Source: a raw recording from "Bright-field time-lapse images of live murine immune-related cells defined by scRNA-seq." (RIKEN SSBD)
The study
The depositors filmed single live mouse cells in bright field, then isolated each with an automated cell picker and profiled it by single-cell RNA sequencing, which gave its type. One set covers three cell lines (T cell, leukemia, hematopoietic progenitor); another covers primary blood CD4+ T, CD8+ T and B cells.

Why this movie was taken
It is one of many single-cell recordings collected to pair label-free images with a sequencing-defined type. This cell was assigned to the T cell line; the three lines were apparently imaged as a mixture (inferred from the file name). Greyscale transmitted light, Nikon Ti2-E, 20x objective, one focal plane; brightness is optical contrast and depends on focus, not a reporter. 30 frames, 1 min apart, 0 to 29 min. The field is a 32 x 32 µm crop, enlarged 4x by interpolation (0.08 µm per pixel as shown; original 0.32 µm), with fixed contrast. The crop appears re-centred on the cell in each frame, so travel cannot be read and neighbours may shift because the crop moves. Any other cell in view is of unknown type. No treatment or stimulus is recorded; medium, temperature and substrate are unknown.

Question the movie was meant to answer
What do the outline, size and internal bright-field texture of this cell look like over 29 min, and do they change?

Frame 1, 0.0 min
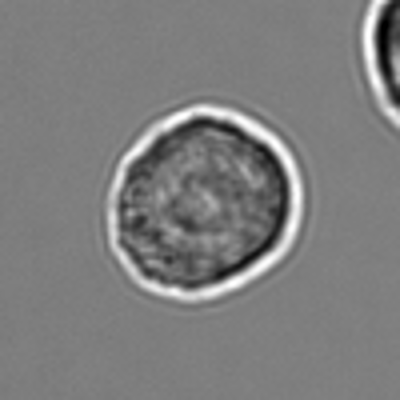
This is a single mouse T-line lymphocyte, identified by sequencing after filming. It has a plasma membrane over a contractile actin cortex, a nucleus that normally fills most of a lymphocyte, and a thin cytoplasm holding mitochondria, vesicles and the centrosome. In other lymphocytes, cortical tension rounds the cell, while local actin growth or membrane-cortex detachment pushes out protrusions or blebs, and a polarised cell gathers its organelles on one side. With no stimulus recorded, the movie probes how much a cell's outline, size and texture vary on their own over half an hour.

At the start the cell is intact and nearly round, about 13 µm across inside its bright refractive rim. That is larger than a resting blood T cell and fits a growing, cycling line. It shows no uropod, large bleb or cleavage furrow, so it is neither overtly migrating nor dividing. It is slightly asymmetric: one flank has a faintly scalloped edge with dark granules beneath it, probably organelle-rich cytoplasm, while the opposite margin is smooth. A rounded central feature, roughly 4 µm wide, could be a nucleolus within a large nucleus, but a single unlabelled focal plane cannot establish that. The neighbour is separate, without visible contact.

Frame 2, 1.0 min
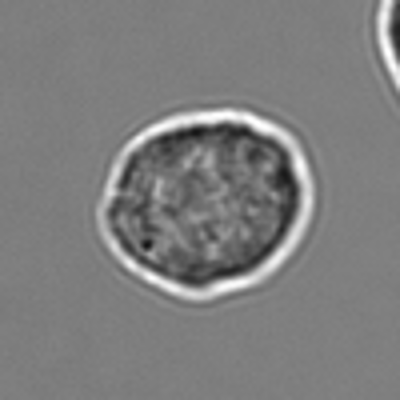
The T cell's cortex is remodelling within a minute. The nearly round cell has become a broad oval, about 15 by 12.5 µm inside its rim, lengthening along one axis and narrowing slightly across it. Its projected area changes little, so this looks more like redistribution than swelling. On the formerly scalloped, granule-rich flank, the membrane now forms a low shoulder bounded by a small notch, and the opposite margin, smooth before, has become gently undulating. Local differences in actomyosin tension or actin growth would probably do this, although a loosely attached, non-spherical cell could also look different simply by rolling.

The interior has changed too: the rounded central feature is no longer distinct, and a compact dark granule under 1 µm wide stands out near the shoulder, perhaps a vesicle or lipid droplet brought into focus. Losing the central feature so quickly weakens the nucleolus reading, but rotation or focus drift could hide one. The cell shows no uropod or sustained polarity.

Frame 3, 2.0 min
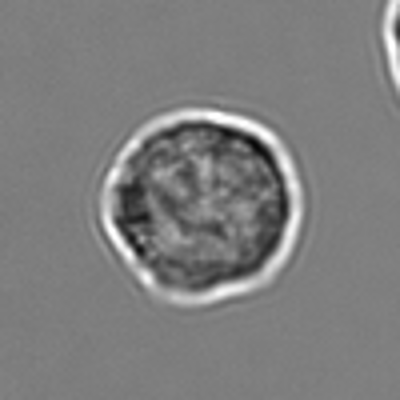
The T cell has rounded up again, so the elongation a minute ago was a brief shape fluctuation rather than the start of spreading or migration. Its long axis has shortened to about 14 µm while its width has grown to nearly the same, with little change in projected area. Cortical actomyosin tension probably pulled the outline back, although rolling of a non-spherical cell remains possible. The shoulder and notch have smoothed out, leaving a flattened margin just below that flank and a shallow dent along the adjacent edge.

Dark, granular material now lies in a denser cluster beneath the same flank that was granule-rich at the start. This hints that organelles such as mitochondria or vesicles stay gathered on one side while the outline fluctuates, which would be harder to keep if the cell were rolling freely. The single compact granule can no longer be followed with confidence. Curved dark bands now cross the centre, perhaps folds of a lobed nucleus, but a focus shift could also produce them.

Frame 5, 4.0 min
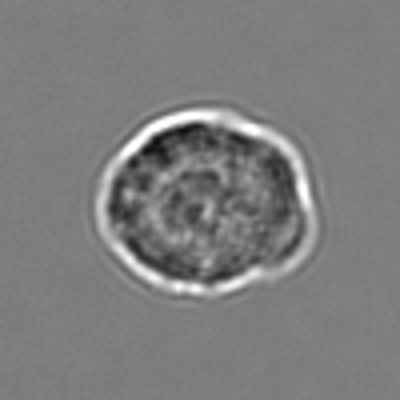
The T cell pushes out a broad, low bulge from the flank opposite its earlier granule cluster, showing that its cortex can yield locally without stimulus. At 3 min the outline is angular, with shallow dents and a pale patch beneath this flank. A minute later the membrane there projects about 1 µm over a base of roughly 4 µm, bounded by a sharp notch. The cell is again oval, about 16 by 13 µm inside its rim. A faint, pale crescent beneath the bulge fits a bleb, in which cytoplasmic pressure lifts membrane off weakened cortex, but actin-driven protrusion or rolling could give this outline. One bulge does not establish migration.

The dark cluster has broken into patches and now extends along the neighbouring margin, weakening my earlier suggestion that organelles stay gathered on one side. A concentric central pattern with a dark core appears, possibly nuclear structure including a nucleolus, though focus or rotation could produce it.

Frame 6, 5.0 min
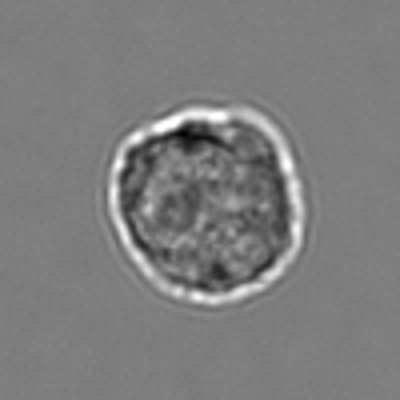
The T cell has lost its earlier bulge and formed a new one elsewhere within a minute, so its cortex yields at shifting sites rather than holding one front. The previous bulge and notch are gone, leaving only a blunt corner. A broad shoulder now rises on an adjacent part of the margin. Beneath it, a dark arc about 4 µm long curves inward from the edge, setting off a paler, smoother cap. This fits a bleb, with cytosol filling the space between lifted membrane and the old cortex, and strengthens that reading over actin-driven protrusion. A membrane fold, a nuclear edge or rolling remains possible.

The cell has shortened to about 14 by 13.5 µm, while its projected area falls by only about 4%. The recoil therefore looks mainly like redistribution of the contents in the plane, with little sign of a change in volume. The concentric pattern has faded to a small ring nearer one flank, so its nuclear identity stays unproven. Dark material remains patchy around the periphery, with no stable polarity.

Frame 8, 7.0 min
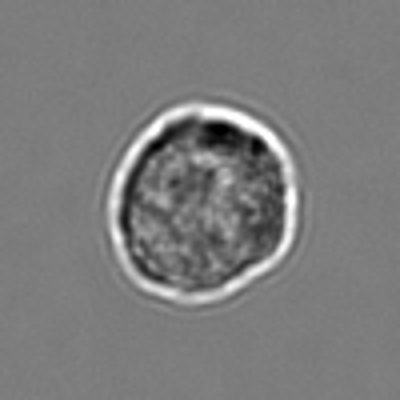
The T cell has drawn its latest bulge back into a rounder outline, so this protrusion, like the earlier ones, lasted only a minute or two. At 6 min the dark arc beneath the shoulder is gone and granular material fills the formerly pale cap, while the cell is angular with flattened sides. By 7 min the shoulder has merged into a smooth curve. In other blebbing cells a bleb grows for 10–30 s, then a new actomyosin cortex assembles under the lifted membrane and pulls it in over 1–2 min (PMC4632591). The timing here fits that sequence, though frames a minute apart cannot resolve it and rolling is not excluded.

Two dense dark patches, about 3.5 and 1 µm wide, now lie beneath that margin. They may be compacted cytoplasm, organelles or folded membrane, although the brighter rim suggests that focus contributes. A shallow dent elsewhere persists from 6 to 7 min, so cortical tension remains uneven. The cell stays about 13 by 14 µm, without sustained polarity. The internal ring became a curved band and then broke up, leaving the nucleus unidentified.

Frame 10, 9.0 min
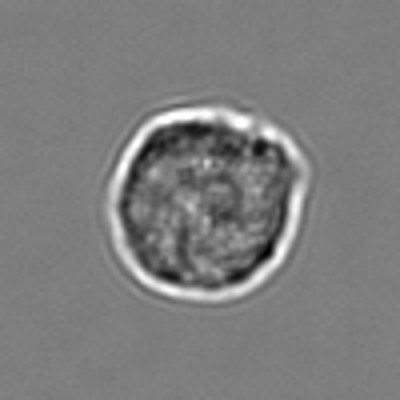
The T cell lengthens again while its margin smooths, then recoils and yields at a small site. By 8 min the dent seen at 6 to 7 min has nearly gone, but the cell has become a smooth oval about 15 by 12.5 µm, with almost unchanged projected area. A uniform cortex would round it up, so tension is probably still uneven, now spread over whole flanks rather than one small patch; tilting of a non-spherical cell is also possible. A minute later the cell is rounder, about 14 by 13 µm, but a blunt point projects roughly 1 µm near the margin where the earlier shoulder withdrew. A notch interrupts the rim beside it. The point is more angular than the previous bulges and has no clear pale cap, so a small actin-driven ruffle or fold is as plausible as a bleb.

The large dark patch under this margin has broken up by 8 min, too fast to support a stable organelle cluster. A compact granule about 1 µm wide lies beneath the notch at 9 min, perhaps a vesicle or infolded membrane, but it cannot be traced reliably to the earlier small patch. A faint ring about 3 µm wide appears near the centre, possibly nucleolar, though focus or rotation could reveal it.

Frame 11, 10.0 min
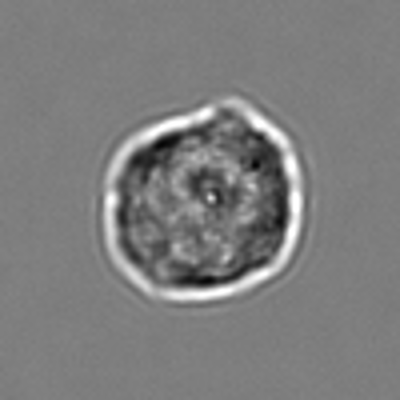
The T cell's cortex yields at yet another site: the blunt point has flattened into the margin, and a new peaked bulge rises about a sixth of the circumference away, beyond the earlier notch. It projects roughly 1 µm over a 3 to 4 µm base, and paler, finely granular cytoplasm fills it where the margin was dark before. This fits cytosol pushing into a weakened patch of cortex, as in a bleb, although the peaked shape also allows an actin-driven ruffle. The neighbouring sides have straightened, perhaps because the surrounding cortex is under tension.

A compact dark granule lies about 1 µm deeper on the same flank. If it is the one seen at 9 min, the cell did not simply turn in plane and carry the point to the new position. Near the centre, a bright spot under 1 µm wide now sits within a dark ring, possibly a refractile vesicle or nucleolar structure, though focus and lensing by a round cell could create it. The cell stays about 14 µm across, with no lasting front.

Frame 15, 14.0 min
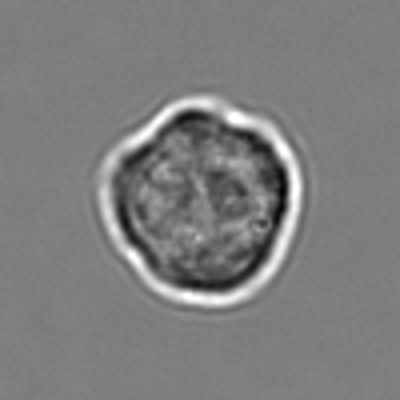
The T cell runs through another cycle of elongation and recoil, then yields at a new site. By 11 min the peaked bulge has broadened into a blunt end. By 12 min the cell is about 16 by 12 µm, its most elongated so far, with a point at the opposite end and a notch along one side. It rounds up by 13 min into a wavy outline, and by 14 min a bulge about 1.5 µm high rises over a 5 to 6 µm base between two shallow dents. Uneven cortical contraction probably drives this; dark material under the bulge and no pale cap make a fresh bleb uncertain.

The dark granule and bright central spot persist from 10 to 12 min, so they are probably discrete vesicles or lipid droplets, and free rolling is unlikely to explain that elongation. From 12 to 14 min their likely counterparts shift together, staying about 5 µm apart while the line between them turns roughly 40°. From 13 to 14 min the rest of the interior turns with them by the same 15° or so. The contents, or the whole cell, therefore probably rotated during the recoil, which explains the shift better than vesicles being transported separately. Still no lasting front forms.

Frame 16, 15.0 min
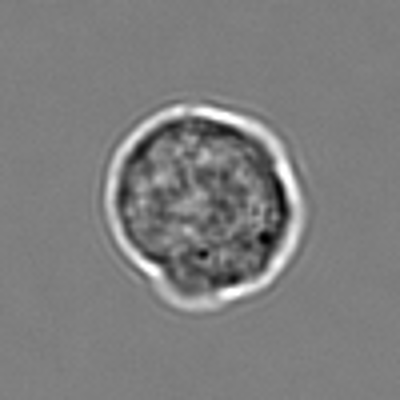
The T cell draws in its broad bulge within a minute and blebs, or seems to, almost opposite it. The old bulge and its flanking dents have flattened into a smooth arc. The new one rises about 1 µm over a base of roughly 5 µm, between two sharp steps in the margin. The dark submembrane band stops at one step, while pale, fairly even cytoplasm fills the bulge under a fainter rim. This fits membrane lifted off weakened cortex more clearly than the 14 min bulge did, although a thin actin-driven lobe could look similar.

Two dark granules, each about 1 µm wide, now stand out, and a third patch lies beside the bulge. One probably continues the earlier dark granule; the other may be the bright spot with its contrast reversed by a focus change. If so, the pair is still about 5 µm apart at nearly the same angle, so in-plane rotation did not carry the old bulge to the new site. Cell size is nearly unchanged.

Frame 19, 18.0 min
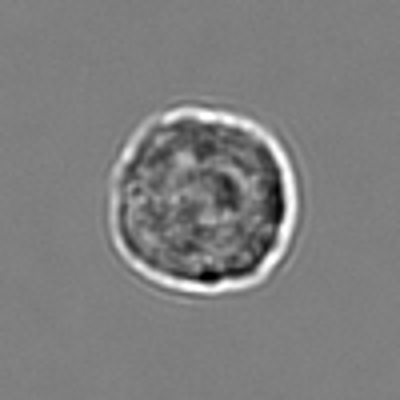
The T cell draws in its last bleb within a minute, and its cortex then gives way only in small, brief places. By 16 min a continuous dark submembrane band crosses the former bleb site, as expected if new cortex had assembled there, although a similar band opposite suggests that focus contributes. A short, faint-rimmed sector under 2 µm long appears on an adjacent flank and is gone by 17 min, when the outline is angular. By 18 min the cell is rounder, about 13 to 13.5 µm across. Two thin, pale stretches of rim, about 3 and 6 µm long and bounded by steps, now lie close together on one side. They may be shallow blebs, but the membrane there barely bulges and the rim on that side has often been dimmer, so tilt or lighting may contribute.

A dark patch stays beneath one flank from 15 to 18 min, outlasting these outline changes; it could be organelle-rich cytoplasm or folded cortex. From 16 to 18 min a curved dark band recurs near the centre and the interior as a whole keeps a recognisable pattern, turning by no more than about 20° each minute. The band is therefore probably real internal structure, perhaps nuclear, and large in-plane rotation is unlikely here. The granule pair can no longer be followed, although one granule stays at nearly the same place from 16 to 17 min.

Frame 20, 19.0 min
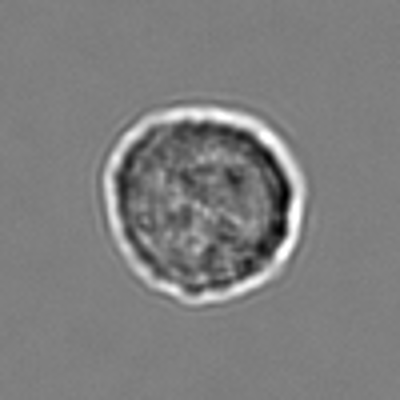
The T cell's cortex closes over the shallow blebs suspected a minute ago. The thin, pale stretches of rim have become thick and continuous, with a dark submembrane band beneath them and no steps. A rebuilt actomyosin cortex would explain this. However, the rim has thickened and the band has darkened around most of the cell, so a focus shift probably contributes and may also account for part of the slight widening, to about 14 by 13.5 µm. The outline is now faintly polygonal, with a blunt corner on the flank holding the persistent dark patch and a small nub nearby, so tension is still uneven but no bleb is clear.

That dark patch has spread into a long arc, with a fainter parallel line about 1 µm inside it. Smoother material lies inward of the line, which could be a nuclear edge or folded cortex. The curved central band has shrunk to a spot about 1 µm wide, so even a feature that lasted three frames cannot be followed as stable nuclear structure. No lasting front appears.

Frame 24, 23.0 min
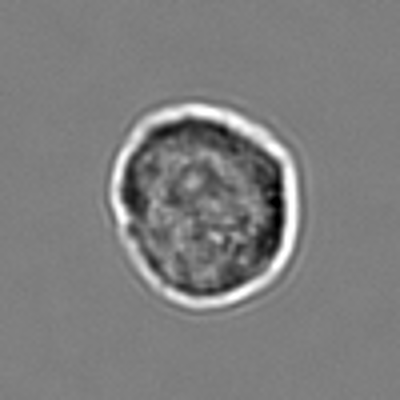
The T cell blebs in quick succession at three sites, apparently replacing each bleb within a minute, so its cortex fails and heals repeatedly. At 20 min a low, thin-rimmed bulge with a base of about 6 µm rises between two steps. By 21 min another has formed a quarter-turn away, and by 22 min a third lies almost opposite that one. Each time, dark material borders the former bleb site one frame later. This fits cytoplasm filling the bleb while a new actomyosin cortex closes it. Because the rim stays sharp elsewhere, focus alone cannot explain the local thinning. The dark patch at the first site moves only about 10° from 21 to 22 min, so a turn of the cell probably did not carry the second bleb to the opposite flank; a turn between 20 and 21 min cannot be excluded.

The 21 min bleb holds a dark granule about 1.5 µm wide, possibly a vesicle that flowed in, which is lost by 22 min. That bleb also displaced the dark patch there, so the patch was not a stable organelle store. By 23 min the cell is a slightly flattened oval, about 14 by 13 µm, with one small notch and no lasting front.

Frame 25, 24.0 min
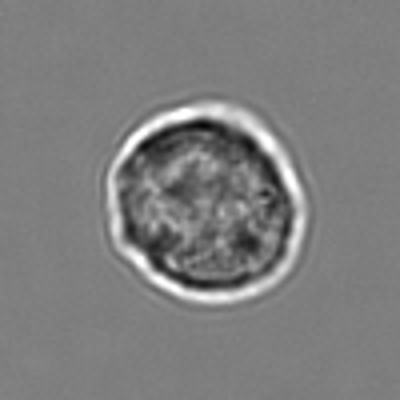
The T cell's cortex yields again, this time probably on two opposite flanks. Next to the small notch seen at 23 min, a shoulder less than 1 µm high now rises over a base of about 6 µm, ending in a sharp corner near the old notch. Its rim is thinner, and the dark band beneath it has become patchy and paler, as expected if cytosol has pushed membrane off weakened cortex.

The opposite flank, flattened over a dense dark band a minute ago, has rounded outward to a blunt corner. Its band has thinned, leaving a patch about 2 µm wide well inside the margin with paler cytoplasm outside it. A relaxing flank would do this, though focus or rotation could also redistribute the dark material.

The long axis has swung by only about 20 to 30°, leaving the cell about 14.5 by 13 µm with nearly the same projected area, so the cell redistributes its contents rather than swelling. The faint central ring has dissolved into a mottled pattern, and the nucleus remains unidentified.

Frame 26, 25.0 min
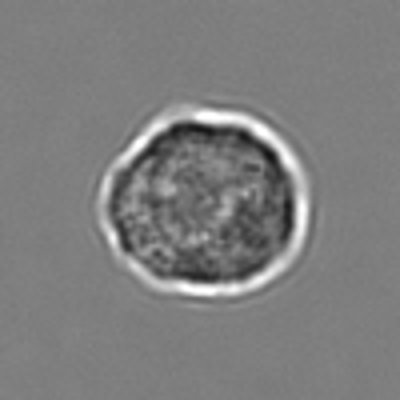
The T cell elongates again as its cortex stays slack along one flank. The shoulder that rose at 24 min has not been pulled back. It bulges further and its sharp corner has softened, with a thin rim extending past the old notch and pale, finely granular cytoplasm beneath it. This fits a bleb still spreading before a new cortex closes it, and it outlasts most earlier blebs. The opposite flank has lost its blunt corner and regained a thick dark band, as expected if its cortex had tightened, though focus may contribute.

The cell is now about 14.5 by 13 µm, with little change in projected area. If a short dark bar is the granule seen a minute ago, the cell may have turned by nearly 30°, and the rest of the interior matches best at a similar turn. A thin, pale-rimmed corner about 2 to 3 µm long lies where that turn would carry a stretch of rim already thin at 24 min, so it need not be a new bleb or ruffle. The same turn means that the bulging flank may not be exactly the same stretch of cortex as before, though turning alone would not explain the elongation. The dark inner patch has dispersed.

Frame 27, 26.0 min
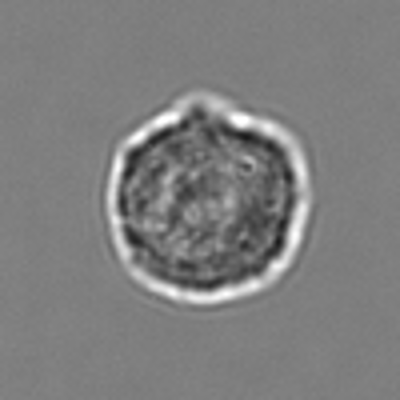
The T cell's cortex gives way where the thin-rimmed corner formed a minute ago. That corner has grown into a peaked bulge about 1.5 µm high over a base of 4 to 5 µm. The dark submembrane band breaks at its base, and dark material reaches into the gap, as expected if cytoplasm is pushing through a local cortical opening into a bleb. The peak also allows an actin-driven ruffle. A granule, probably the earlier dark bar, has barely moved, so the bulge grew nearly in place and was not turned into view.

The flank that had stayed slack has straightened and regained a dark band, fitting a closing cortex. Just beside it, a formerly flattened margin has rounded outward, with paler granular cytoplasm outside an inward-running dark arc. This may be a second, shallow bleb over old cortex. Apart from the peak, the cell is again nearly round, about 14 µm across; the recoil may have raised pressure and fed the new bulge.

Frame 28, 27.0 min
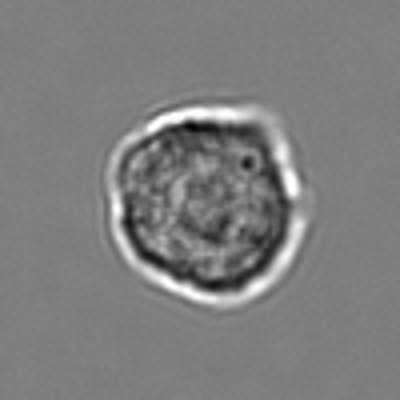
The T cell draws in its peaked bulge within a minute, while its cortex yields at other sites. A thick rim and continuous dark band now cross the old peak's base, as expected if actomyosin had closed the opening. About a tenth of the circumference away, the margin forms a broad corner with a fainter rim, perhaps a small bleb or ruffle. The nearby granule keeps nearly the same angle, so in-plane rotation did not carry the peak there.

A shallow, thin-rimmed bulge with pale granular cytoplasm has also formed on the flank beyond the old peak, bounded by steps. Opposite it, a small nub under 1 µm high interrupts the rim. The other shallow bulge from 26 min has flattened over a dense dark band, which supports its having been a bleb.

The granule is now a round spot about 1 µm wide inside a pale ring. It is probably a vesicle or lipid droplet whose appearance changed with focus. The cell remains about 13.5 µm across, without a lasting front.

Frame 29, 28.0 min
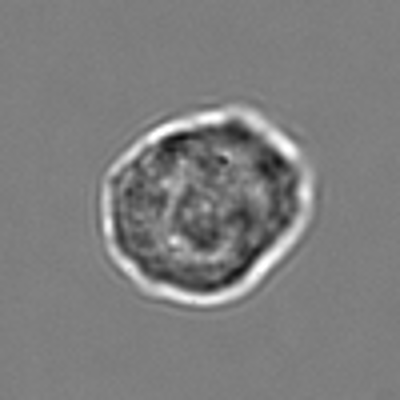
The T cell elongates again as its cortex yields on two opposite flanks, reaching about 15 by 13 µm. On one, the small nub seen at 27 min has probably widened into a shoulder with a base of about 6 µm. A dark patch and fainter arc lie about 1.5 µm inside it, as expected if membrane has lifted from old cortex and cytoplasm has filled the space. The opposite flank extends beneath a thin dark band, while the margins between them straighten, suggesting that their tighter cortex squeezes contents toward both ends.

The peripheral granule shifts roughly 2 µm around the cell, and the blunt corner moves the same way. Part of that displacement may be turning, but the central pale streak and curved dark band hardly follow, so the whole cell did not simply rotate in plane. These central features now frame a rounder region, perhaps nuclear structure, though focus could reveal it. Both ends bulge, but neither has become a sustained front.

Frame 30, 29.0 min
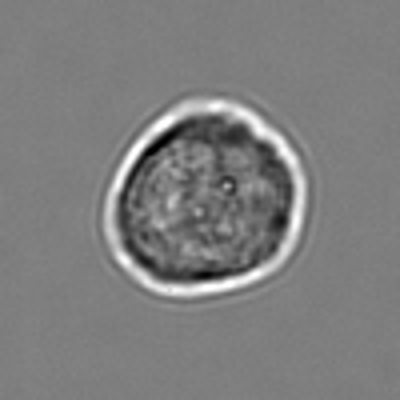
The T cell recoils from its two-ended elongation within a minute, rounding to about 14 by 13 µm. Both end bulges flatten over darker submembrane bands, as expired blebs would when actomyosin rebuilds beneath them, although the brighter rim all round suggests that focus contributes. The cortex yields next on the margin between them: the blunt corner becomes a dome about 1 µm high over a 6 µm base, with a fainter band and a new notch at one side.

A vesicle or lipid droplet, now a bright core in a dark ring, probably is the dark granule seen a minute ago, carried about 2 µm inward. The rounder central region has dissolved, so the nucleus stays unidentified.

Over 29 min, bulge sites change from minute to minute and the internal pattern is only occasionally recognisable in the next frame, while projected area varies by only a few per cent with no trend. The long axis ranges from about 13.5 to 16 µm and the width from 12 to 14 µm. Uneven cortical tension with repeated blebbing best explains this. The cell never shows a lasting front, division or the fragmentation of late apoptosis, though viability was not tested.

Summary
A lymphocyte's shape depends on a contractile actomyosin cortex under the plasma membrane. Where that cortex weakens, internal pressure can lift the membrane into a bleb. In other cells a bleb grows for 10–30 s, then a new cortex forms and pulls it back over 1–2 min (PMC4632591). This T-line cell probably repeats that cycle throughout, without a recorded stimulus. It starts nearly round, then elongates and recoils repeatedly, most strongly at 1, 4, 8, 11–12 and 28 min and more weakly at 25 min. A pale bulge over a dark arc appears at 5 min and is withdrawn by 7 min. The clearest bleb, at 15 min, is pale-filled and thin-rimmed between two steps; a dark band crosses its site by 16 min. Three bulges follow at separate sites from 20 to 22 min, and a peaked one grows from 25 to 26 min and retracts by 27 min. Most are seen for only one or two frames, so some may be missed. Cytoplasmic granules and dark patches regroup meanwhile, and no lasting front, cleavage furrow or late-apoptotic fragmentation appears.

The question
The movie answers partly. The outline clearly changes: the cell alternates between nearly round (2, 18 min), locally bulged (15, 26 min) and oval (1, 4, 8, 12, 28 min). Its size does not: projected area varies by about 3% with no trend, while the long axis ranges from about 13.5 to 16 µm and the width from 12 to 14 µm. Redistribution is therefore likelier than growth, although one plane cannot give volume. The texture also changes, from dark patches at 7 min to discrete granules at 15 min and a ring-like granule at 29 min. It is usually unrecognisable a minute later, but holds at 11–12, 13–14 and 16–17 min. Turns of 15–40° account for some changes (12–14 min, probably 24–25 min); focus and organelle movement cannot be separated for the rest. The nucleus is never identified. Three other T-line cells filmed in this set also make small bulges at shifting sites, whereas one leukemia and one progenitor cell each keep a single large knob for nearly the whole recording. Shifting bulges may therefore be usual for this line, but so few cells cannot establish a difference.

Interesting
1. The cell moves its bulges between sites, sometimes to nearly opposite flanks (14–15, 21–22 min), and its small-scale outline shows no memory from one minute to the next. Cortical weakness may arise at shifting places, or closing one bleb may raise pressure that opens another. Repeated bulging is clear; blebbing is likely; coupling is a guess. Film labelled actin, myosin and membrane every few seconds, with and without myosin inhibition, and test whether site order differs from random.

2. The cell bulges often but never polarises. In other T cells, disrupting microtubules (PMC2808253) or lowering Arp2/3 (PMC7028084) replaces a stable front with blebbing, so a weak branched-actin or microtubule system is one possible cause. It may instead lack adhesion, confinement or a chemokine cue, or be stressed or dying early. The absence of a lasting front is clear in this plane; its cause is unknown. Compare adhesive, confined and chemokine conditions, with viability and annexin V dyes.

3. The cell probably carries refractile vesicles or lipid droplets that move during recoil (12–14, 28–29 min). From 12 to 14 min a pair keeps its 5 µm spacing while turning about 40°, so the contents probably rotate as a whole; at 28–29 min one granule moves inward alone, so shape change may also stir the cytoplasm. Discrete bodies are likely, but their identity and transport are uncertain. Combine lipid, lysosome and nuclear dyes with fast z-stacks.

